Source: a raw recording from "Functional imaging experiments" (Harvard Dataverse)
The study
27 tethered flies, each expressing GCaMP6s and tdTomato in one mushroom body output neuron type (MBON03, MBON04 or MBON22), were imaged in five 5-minute trials: alone, before, during, and 1 h and 2 h after a second fly entered the arena. Some flies were single-housed and others group-housed (inferred from file labels).

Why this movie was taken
It is trial 2 of 5 ("before") for one adult female Drosophila, apparently group-housed, head-fixed on an air-supported ball. The second fly is in a waiting room, out of sight; the earlier alone trial is the control. Single-plane two-photon imaging shows MBON04 neurites in three panels of one field: top, GCaMP6s (green, calcium); middle, dF/F from black (0 or less) to pale yellow (2 or more), with F0 each pixel's 20th percentile; bottom, tdTomato (magenta, calcium-insensitive). 300 frames, 1.00 s apart, each averaging 8 raw frames; 0.311 µm/pixel; orientation unknown. Frames are rigidly aligned and smoothed; edges may be filled by reflection. Focal drift, deformation and bleaching are uncorrected, so changes shared with tdTomato may not be calcium. The authors excluded the first minute, when scanning onset may affect fluorescence. No timed stimulus; walking is not shown.

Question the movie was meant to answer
What is MBON04 calcium activity like, over time and across its neurites, while the second fly is out of sight?

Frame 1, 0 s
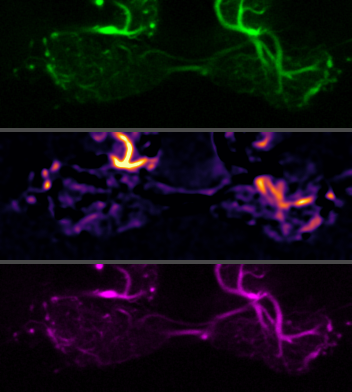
MBON04 is a mushroom body output neuron, known from other work as the glutamatergic β'2mp-bilateral cell, with sparse dendrites in the β'2mp compartment and dense axons on both sides of the brain (PMC4273437). Its dendrites sum Kenyon cell input, local dopamine adjusts those synapses, and its axons pass the result on. Here dense, beaded arbors on both sides are linked by fibres crossing the midline; their density suggests that they are mainly axonal, though this plane cannot prove it. Firing and synaptic input admit calcium, which brightens GCaMP6s, while tdTomato reports only how much neurite is in focus. With the partner fly out of sight, the experiment probes the neuron's ongoing activity before any encounter.

The neuron starts in an uneven state. dF/F is highest in the curved neurite and its basal branch on one side, near the top of the scale, and moderate in the descending branches opposite. The thick looping neurites and the main midline tract sit near baseline, with only a thin crossing strand slightly raised. The curved and looping neurites carry about twice as much GCaMP6s per tdTomato as the arbors, so they may be another labelled cell or a process with different resting calcium, rather than neurites feeding the arbors. The hot spots could be local calcium, but tdTomato also fills them, so a different focus or position is equally plausible. Scanning onset may add to the signal, so this is not yet a resting level.

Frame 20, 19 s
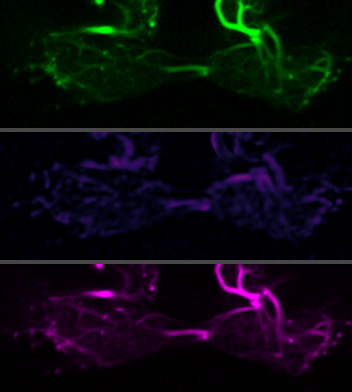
MBON04's calcium probably eases across both arbors here, while the brain also moves through the imaging plane. Measured against tdTomato, GCaMP6s in the fine mesh rises about 10% in the first 2 s, then falls about 15% by 19 s, although tdTomato in the mesh hardly changes. A rise and fall shared by both sides fits declining activity throughout the arbors, but it comes straight after the laser starts scanning, so scanning onset may explain part or all of it.

The hot spots behave differently. The curved neurite stays high to about 3 s, fades by 10 s, partly recovers at 13 s, then drops steeply between 16 and 19 s. Its tdTomato follows the same course, falling to well under half its value at 2 s, while the thick looping neurites brighten in both channels. A calcium fall would not redraw tdTomato this way, so the curved neurite's bright start was positional. In the opposite descending branches both changes mix. By 19 s, dF/F is low and more even, and the plane is probably closer to the one that sets each pixel's F0. Movements of the fly's body could shift the brain, but its walking is unseen.

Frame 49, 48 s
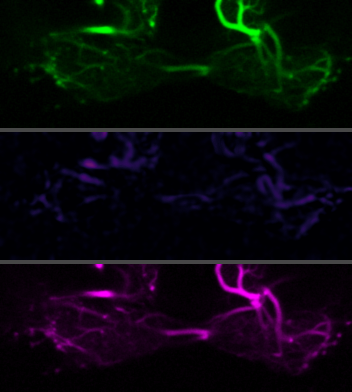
MBON04 probably gives two small calcium rises while the brain keeps shifting through the imaging plane. Relative to tdTomato, the fine mesh of both arbors gains about 13% between 21 and 25 s, falls back by 29 s, rises again to about 34–36 s and then declines to its lowest level so far by 42–48 s. tdTomato in the mesh stays nearly constant throughout, so these swings are unlikely to be focus. They fit brief bouts of firing over a falling background, although scanning onset may still contribute.

The larger changes are positional. The curved neurite approaches the top of the dF/F scale at 34 s, but tdTomato more than doubles there within a few seconds while the thick looping neurites opposite dim, and both reverse by 38 s. The opposite descending branches mix the two effects: tdTomato reveals them at 34 s, yet their GCaMP6s also rises relative to tdTomato. The midline tract's lower dF/F at 48 s than at 19 s fits the same easing of calcium, with only a few per cent of change relative to tdTomato. Movements of the fly probably drive the shifts, but they are unseen.

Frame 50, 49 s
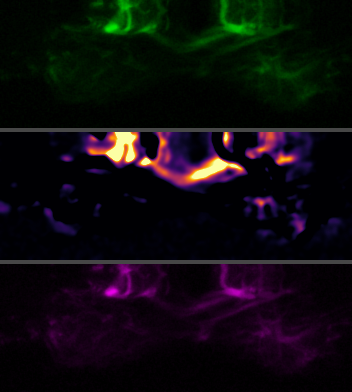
MBON04 is abruptly displaced within one second, probably because the fly made a vigorous movement. In other head-fixed flies, struggling, proboscis extension or swallowing can shove the brain this way, but behaviour is unseen here. The thick looping neurites and the straight midline tract largely vanish in both GCaMP6s and tdTomato, the peripheral arbors lose their sharp beads, and other vertical neurites and a V-shaped crossing bundle appear. Calcium cannot redraw tdTomato, so the plane now cuts a different depth, with further blur probably from motion during the averaged second.

The saturated dF/F along that bundle and the upper neurites is therefore not evidence of firing: those pixels are normally nearly empty, so their F0 is tiny. The bundle looks somewhat stronger in GCaMP6s than in tdTomato, so a movement-linked calcium rise could be hidden, but this depth has no baseline. The bundle does expose more of the cell's fibres crossing the midline.

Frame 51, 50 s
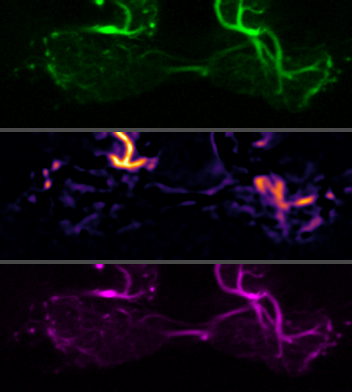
MBON04 springs back almost to its earlier position within a second, consistent with a brief body movement that pushed the elastic brain and then let go. tdTomato again shows the looping thick neurites, the straight midline tract, the descending branches and the sharp peripheral beads, while the V-shaped bundle gives way to thin crossing strands.

The return also tests for a calcium event hidden in the jolt. Relative to tdTomato, GCaMP6s in the fine mesh of both arbors is about 15% higher than just before the jolt, and the limb descending into one arbor is about 30% higher, while the curved and looping neurites and the midline tract hardly change. A modest bilateral calcium rise has therefore probably accompanied or followed the movement. It could reflect movement-linked input, but one coincidence cannot show that, and residual displacement may contribute. A large cell-wide event remains unlikely.

The curved neurite's high dF/F repeats the pattern of 0 and 34 s. tdTomato is also strong there and its ratio to GCaMP6s is unchanged, so that signal is positional. The opposite descending branches combine this shift with a probable share of the calcium rise.

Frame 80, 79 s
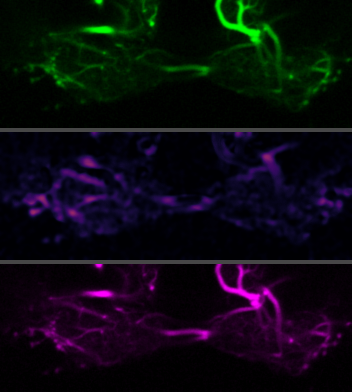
MBON04's calcium rises for a few seconds after the jolt, then falls to its lowest level yet. Relative to tdTomato, the fine mesh of both arbors peaks at about 52 s and the limb descending into one arbor rises with it; both fall sharply by 57 s and continue down to a minimum near 66 s, just after the excluded first minute. The decline takes some 14 s, much slower than GCaMP6s dims after one brief rise, so activity probably dwindles rather than stops at once. tdTomato in the curved neurite weakens over the same time, so the brain is also easing back through the plane, and that neurite's fading is positional.

The neuron then recovers. From 66 to 72 s mesh GCaMP6s gains about 20% in both arbors with tdTomato steady, and it holds this level to 79 s, as renewed firing would produce. By 79 s the plane has shifted: tdTomato nearly loses the curved neurite and reveals spoke-like branches in the arbor on that side. Their raised dF/F and the brighter midline tract are mainly positional, because the tract gains almost nothing relative to tdTomato.

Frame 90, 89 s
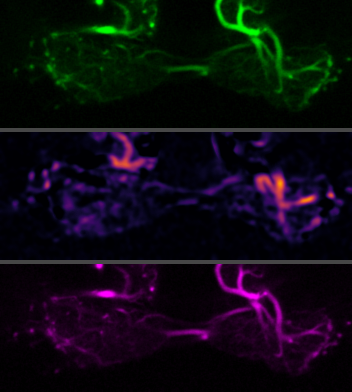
MBON04 gives a modest calcium rise at the end of this interval, while the brain rocks back and forth through the imaging plane. Relative to tdTomato, the fine mesh of both arbors stays level to 81 s, flickers up at 82 s, then climbs from about 84 s to a peak near 89 s. The limb descending into one arbor gains nearly 20% over those last seconds. tdTomato in mesh and limb hardly changes, so a bout of firing is more likely than refocusing, and its gradual climb suggests sustained or repeated input rather than one brief event.

The rocking produces the most conspicuous changes. The spoke-like branches seen at 79 s fade by 81 s, return at 84 s and give way to the curved neurite at 86 and 89 s. tdTomato exchanges the same branches, so the quiet-looking state at 81 s probably lies between two depths, each exposing different neurites. The midline tract's patches reappear with the spokes and are positional too. The opposite descending branches peak at 89 s for both reasons: the plane now shows more of them, and calcium has risen. Body movements could drive the rocking, but they are unseen.

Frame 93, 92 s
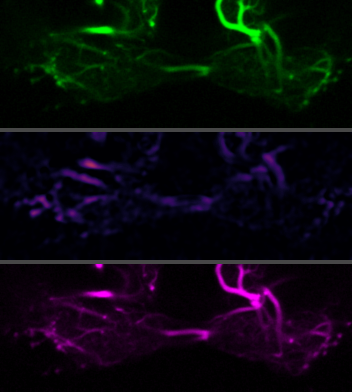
MBON04's calcium falls over about three seconds while the brain slides from one exposed depth to the other. Between 89 and 92 s GCaMP6s drops about 15% relative to tdTomato in the fine mesh of both arbors, and about 20% in the limb descending into one of them, although tdTomato there stays nearly constant. A shared fall at this speed fits GCaMP6s dimming after a bout of firing ends.

The curved neurite and the spoke-like branches report the movement instead. The curved neurite weakens slightly by 90 s and sharply by 91 s, when neither pattern dominates, and by 92 s the spokes are raised. tdTomato follows the exchange, dimming in the curved neurite as it reveals the spokes. Passing through a quiet state supports the idea that it lies between the two depths. The midline tract brightens patchily with the spokes, as at 79 and 84 s, while its GCaMP6s falls slightly relative to tdTomato. This fits fibres shifting through focus, not calcium rising along the tract.

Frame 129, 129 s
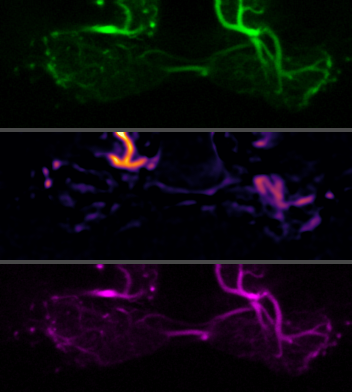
MBON04 dips to its quietest state and then switches on for roughly 15 s. After a small rise near 100 s, calcium falls across both arbors to a minimum at 108 s. GCaMP6s in the fine mesh then rises about 40% relative to tdTomato within four seconds, mostly between 109 and 110 s. The limb descending into one arbor follows more slowly, still low at 110 s and highest at about 117–120 s. The mesh stays raised at 117 s and has faded to about its average level by 127 s. tdTomato in the mesh hardly changes, so this is a bilateral calcium increase, probably from ongoing input or internal state, since no stimulus was given. Its persistence suggests prolonged or repeated firing, and its spread through dense, probably axonal arbors suggests that the output terminals share it.

The curved and looping neurites stay flat relative to tdTomato throughout, so they do not take part. By 129 s the arbor-wide rise has gone and the brain has shifted to the alternate depth. The curved neurite approaches the top of the dF/F scale, but tdTomato also more than doubles there while the thick looping neurites dim, so this larger signal is positional.

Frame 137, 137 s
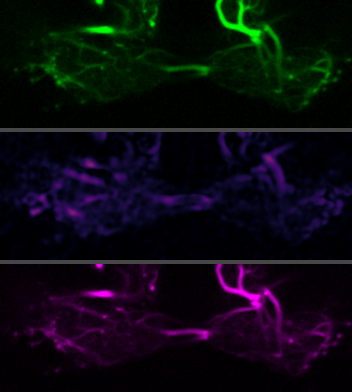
MBON04 produces another bilateral calcium rise, shorter than the one at 110–125 s. After 129 s the curved neurite fades and dF/F is low almost everywhere at 130 s. By 132 s GCaMP6s in the fine mesh has risen about 25% relative to tdTomato, most clearly on the curved neurite's side, with a weak rise in the crossing fibres. The limb descending into the opposite arbor follows about a second later, peaking at 133 s. tdTomato in the mesh and limb is almost unchanged, so a shift in depth is unlikely to explain this. The descending branches and side branch brighten with the mesh and also rise relative to tdTomato, so they probably share the calcium signal. The mesh fades over the next five seconds, which fits GCaMP6s decay after a short burst of activity, perhaps driven by Kenyon cell input.

By 136–137 s the brain has moved to the spoke-revealing depth: tdTomato shows the spokes and loses the curved neurite, and the midline tract brightens with them again. That late pattern is mainly positional, although the faint remaining mesh signal probably includes residual calcium.

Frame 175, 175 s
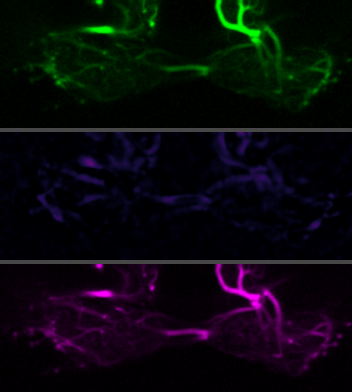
MBON04's arbors go through two further bouts of raised calcium, with a quiet spell between them. Relative to tdTomato, the fine mesh of both arbors dips at 142 s, recovers to a peak near 149 s, and drops about 15% to a low level from 156 to 161 s. At 156 s the mesh is almost dark while the spokes and midline tract keep their raised pattern, so this depth alone does not produce the mesh signal. A second rise begins at 162–163 s, reaches about 18% by 165 s and persists to about 173 s, in the descending limb as well as the mesh. It lasts some 10 s, which suggests prolonged or repeated firing rather than one brief burst. tdTomato in the mesh stays close to constant.

The curved neurite's visit to the top of the dF/F scale at 162 s is positional, because tdTomato doubles there in the same second; it appears again, more weakly, at 173 s. The mesh rise starts as the brain returns from the first of these displacements, which hints at movement-linked input without establishing it. By 175 s calcium has fallen below its average level in both arbors.

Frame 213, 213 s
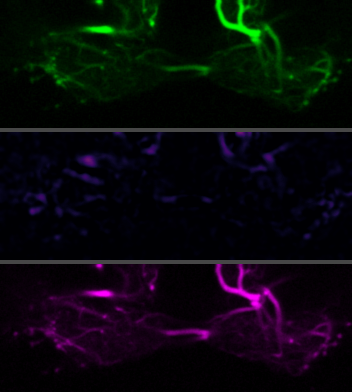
MBON04 is at its quietest sustained level here, with only small, short calcium rises. Relative to tdTomato, the fine mesh of both arbors falls to about 15% below its usual level at 186 s and then stays low. Brief rises of roughly 10–15% appear at about 191, 202 and 208 s, in both arbors and in the limb descending into one of them, and each is gone within a few seconds. tdTomato in the mesh is steady, so these are probably small bursts of activity on a low background rather than focus changes. The weak signal in the arched crossing branch at 175 s fades by 188 s along with the mesh, as easing activity would produce.

The more conspicuous change, at about 193–194 s, is a slip toward the spoke-revealing depth. The spokes brighten with the edges of the midline tract, and tdTomato in the spokes rises by more than half within two seconds. The mesh is low relative to tdTomato at that moment, so this signal is positional. The tract brightens at its ends and along its edges, around a dark core, as expected if fibres shift through focus.

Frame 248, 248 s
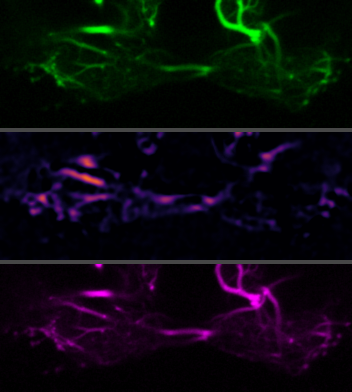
MBON04 breaks its quiet spell and stays active for about 30 s. GCaMP6s in the fine mesh steps up relative to tdTomato at 218 s and again at 221–222 s, peaking at 224 s about 28% above its level at 217 s, in both arbors at once. It eases by 231 s, rises again to a peak at 236–237 s, eases by 239–242 s and recovers briefly at 245 s. Between these peaks it stays above the level of the preceding quiet spell, and the limb descending into one arbor follows the same course. tdTomato in the mesh varies by only a few per cent. Repeated bursts of firing on a raised background would explain this, though with no timed stimulus their trigger is unknown.

Movement continues separately. At 229 s the brain visits the curved-neurite depth for about a second, and it slips repeatedly toward the spoke-revealing depth. At 248 s the spokes are as high as at 236 s and tdTomato shows them more sharply, yet most of the mesh has dimmed, so this depth alone does not light the mesh. The spokes and the patchy tract edges are therefore mainly positional, while the mesh and limb report activity.

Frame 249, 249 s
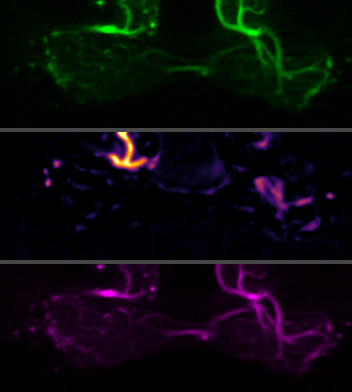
MBON04 jumps from the spoke-revealing depth to the curved-neurite depth within one second, probably because an unseen body movement shifted the brain. tdTomato loses the spokes and reveals the curved neurite with its basal branch, along with the opposite descending branches and side branch. At 89–92 s a swap in the other direction took about three seconds and passed through a quiet state, so this one is faster.

The speed also tests the earlier readings. The spokes and the patchy edges of the midline tract fall from clearly raised to almost nothing in one second, faster than GCaMP6s usually dims, and tdTomato in the spokes halves with them, which strengthens the view that their signal was positional. The curved neurite nears the top of the dF/F scale because it is usually out of focus, giving it a low F0: tdTomato there nearly triples in the same second and its ratio to GCaMP6s is unchanged. In the fine mesh, GCaMP6s falls slightly relative to tdTomato, to just below its average level, so arbor calcium is probably easing and the movement has brought no activity throughout the neuron so far.

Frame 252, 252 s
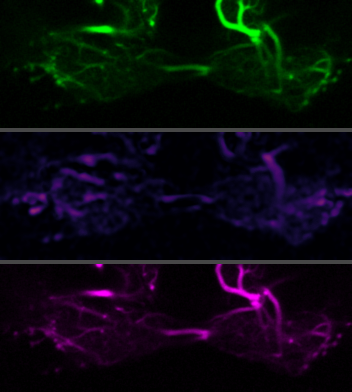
MBON04 snaps back to its usual depth by 250 s, then begins another bilateral calcium rise. The curved neurite falls from near the top of the dF/F scale to almost nothing in one second, too fast for GCaMP6s decay, and tdTomato loses it too, so its signal was positional.

At 250 s the fine mesh is still dark. From 250 to 252 s GCaMP6s in the mesh rises about 25% relative to tdTomato in both arbors, while tdTomato there does not change. dF/F shows the rise first in the arbor with the descending branches, but measured against tdTomato the other arbor has also begun to brighten by 251 s. A shared rise over two seconds fits a short burst of firing. The limb descending beside the looping neurites takes part, gaining about 30% while its tdTomato changes by only a few per cent, so its brightening reflects calcium rather than a slip in depth. The looping neurites themselves stay flat. The spokes and patchy tract edges probably combine a little of the calcium rise with small shifts. The rise follows the jolt closely, hinting at movement-linked input, but one coincidence cannot establish that.

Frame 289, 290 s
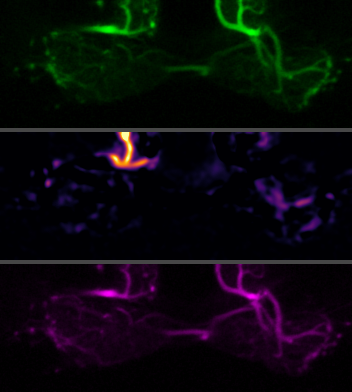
MBON04 rises and falls repeatedly over this interval, in both arbors together. The rise at 252 s has faded by 258 s. Relative to tdTomato, the fine mesh then rises from its low at 259–261 s to a peak at 263 s, is low again at 267 s, is raised from 269 to 273 s, and dips at 275 s. It climbs to the largest peak here at 281–283 s, about 20% above the dip, and falls back by 286 s. The limb descending into one arbor follows each rise a second or so later and reaches its highest level of the interval at 283 s. tdTomato in the mesh varies by only a few per cent, so these are probably successive bouts of firing some 8–11 s apart.

The spokes and patchy tract edges follow their own course, strong at 258–260 s and strongest at 284–286 s, just as the mesh is fading. tdTomato in the spokes rises with them, so they mainly track depth. By 290 s the brain has moved to the alternate depth. tdTomato reveals the curved neurite and opposite side branch and dims the thick looping neurites, so the near-saturated dF/F is positional. dF/F in the mesh looks dark because less of it is in focus, yet GCaMP6s there has already risen slightly relative to tdTomato, so another response may be starting.

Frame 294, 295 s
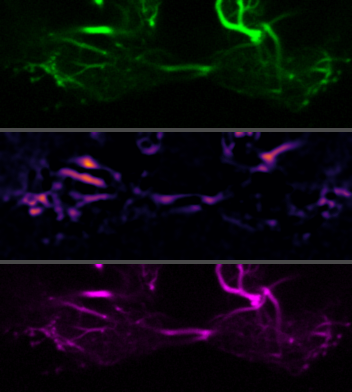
MBON04 returns from the curved-neurite depth within one second, with a bilateral calcium rise around the movement, before drifting to the spoke-revealing depth. By 291 s the curved neurite has fallen from near the top of the dF/F scale to almost nothing and is largely lost from tdTomato, confirming that its signal at 290 s was positional. The fine mesh is now raised, about 9% higher relative to tdTomato than a second earlier, more in the arbor on that side and less opposite. It then eases over about four seconds, as GCaMP6s could after a burst of firing. The limb descending into the opposite arbor stays raised to 295 s while its tdTomato hardly moves until the last second, so activity probably outlasts the visible mesh signal. The rise is another close behind a jolt, which favours movement-linked input slightly but does not establish it.

From 293 to 295 s the spokes, the side twig beside the thick looping neurites and the patchy tract edges brighten steadily while mesh dF/F fades. tdTomato shows the spokes and twig more clearly and dims the opposite descending branches, so the brain is probably creeping through the plane at the same time.

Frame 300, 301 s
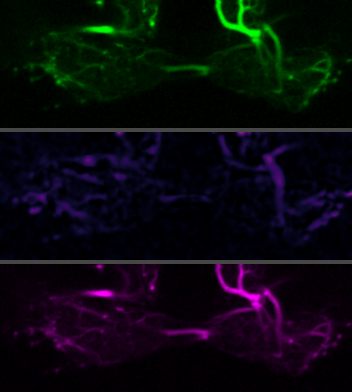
MBON04 gives one last bilateral calcium rise, set apart from the movement around it. At 295–296 s the spokes and patchy tract edges fall from clearly raised to almost nothing in one second, too fast for GCaMP6s decay, and tdTomato in the spokes drops with them, which supports the earlier reading of a slow slip through the plane. The fine mesh stays dark through 297 s. At 298 s GCaMP6s there is about 17% higher relative to tdTomato, most clearly in the spoke-side arbor but also opposite, and it fades only slightly by 301 s. tdTomato in the mesh is unchanged, so a short burst of firing is the likeliest cause. The limb descending beside the looping neurites rises at the same time and remains high to 301 s with steady tdTomato. Its weaker signal at 296 s, when the mesh is dark, is left from the previous rise, because the limb dims more slowly than the mesh.

With the partner out of sight, this MBON04 therefore shows modest, recurring calcium rises at irregular intervals, shared by both arbors. The strongest dF/F signals come mainly from brain motion.

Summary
MBON04 is known from other work to collect Kenyon cell input through sparse dendrites in β'2mp and to send dense, glutamatergic axons to both hemispheres (PMC4273437). Here dense, beaded, probably axonal arbors on the two sides are joined by crossing fibres. Measured against tdTomato, GCaMP6s in both arbors, in the limb descending into one of them and, more weakly, in the crossing fibres rises and falls together by some 10–40%. The main peaks after the first minute are near 89, 110–120, 132, 149, 165, 224, 237, 252, 263, 272, 283, 291 and 298 s. Some fade within seconds; others last 10 s or more, and calcium stays raised from about 218 to 248 s. It is lowest at 66 and 108 s and low from about 178 to 217 s, apart from small rises at 191, 202 and 208 s.

The largest dF/F signals come mainly from brain movement, probably driven by the fly's body. The brain repeatedly moves between a depth exposing the curved neurite (0, 50, 129, 162, 249, 290 s) and one exposing spoke-like branches (154, 194, 248, 286, 295 s), with a violent jolt at 49 s. tdTomato is redrawn with these shifts.

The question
This movie answers in good part for one fly. While the second fly is out of sight, MBON04 shows modest, irregular, bilateral activity: the two arbors correlate at about 0.87 with no delay at one-second resolution. Shifts in position explain under 10% of this arbor signal but nearly all of the curved neurite's brightness, so it is unlikely to be focus. The midline tract carries less than half of the arbor signal, and the curved and looping neurites almost none. The intense signals at 0, 49, 249 and 290 s in the curved neurite or V-shaped bundle are mainly positional. In the same fly's alone trial the arbors fluctuate in the same bilateral way, at least as strongly, so this trial shows no sign that the hidden fly raises activity; one fly cannot settle that. Bursts shorter than a second are not resolved.

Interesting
1. The curved and looping neurites stay almost flat beside arbors that change by up to 40%, and hold about twice as much GCaMP6s per tdTomato, with a sharp boundary. They may belong to another labelled cell, or be processes with high, steady calcium. Confidence: high in the difference, low in its cause. Test: trace single labelled MBON04 cells in a volume, then image the same neurites.

2. The two arbors rise together, suggesting shared input or firing carried through crossing fibres, while the descending limb often lags by about a second. Confidence: high in the synchrony, low in its cause. Test: fast volumetric imaging, then cut the crossing fibres or silence Kenyon cells on one side.

3. After the first minute, five of nine abrupt moves to the curved-neurite depth (129, 162, 249, 262, 290 s) are followed within three seconds by an arbor rise, as is the 49 s jolt; randomly chosen times do nearly as well about 7% of the time. Movement-linked input, perhaps dopaminergic, is possible. Confidence: low. Test: align many jolts to ball and body video, with a calcium-insensitive green control.

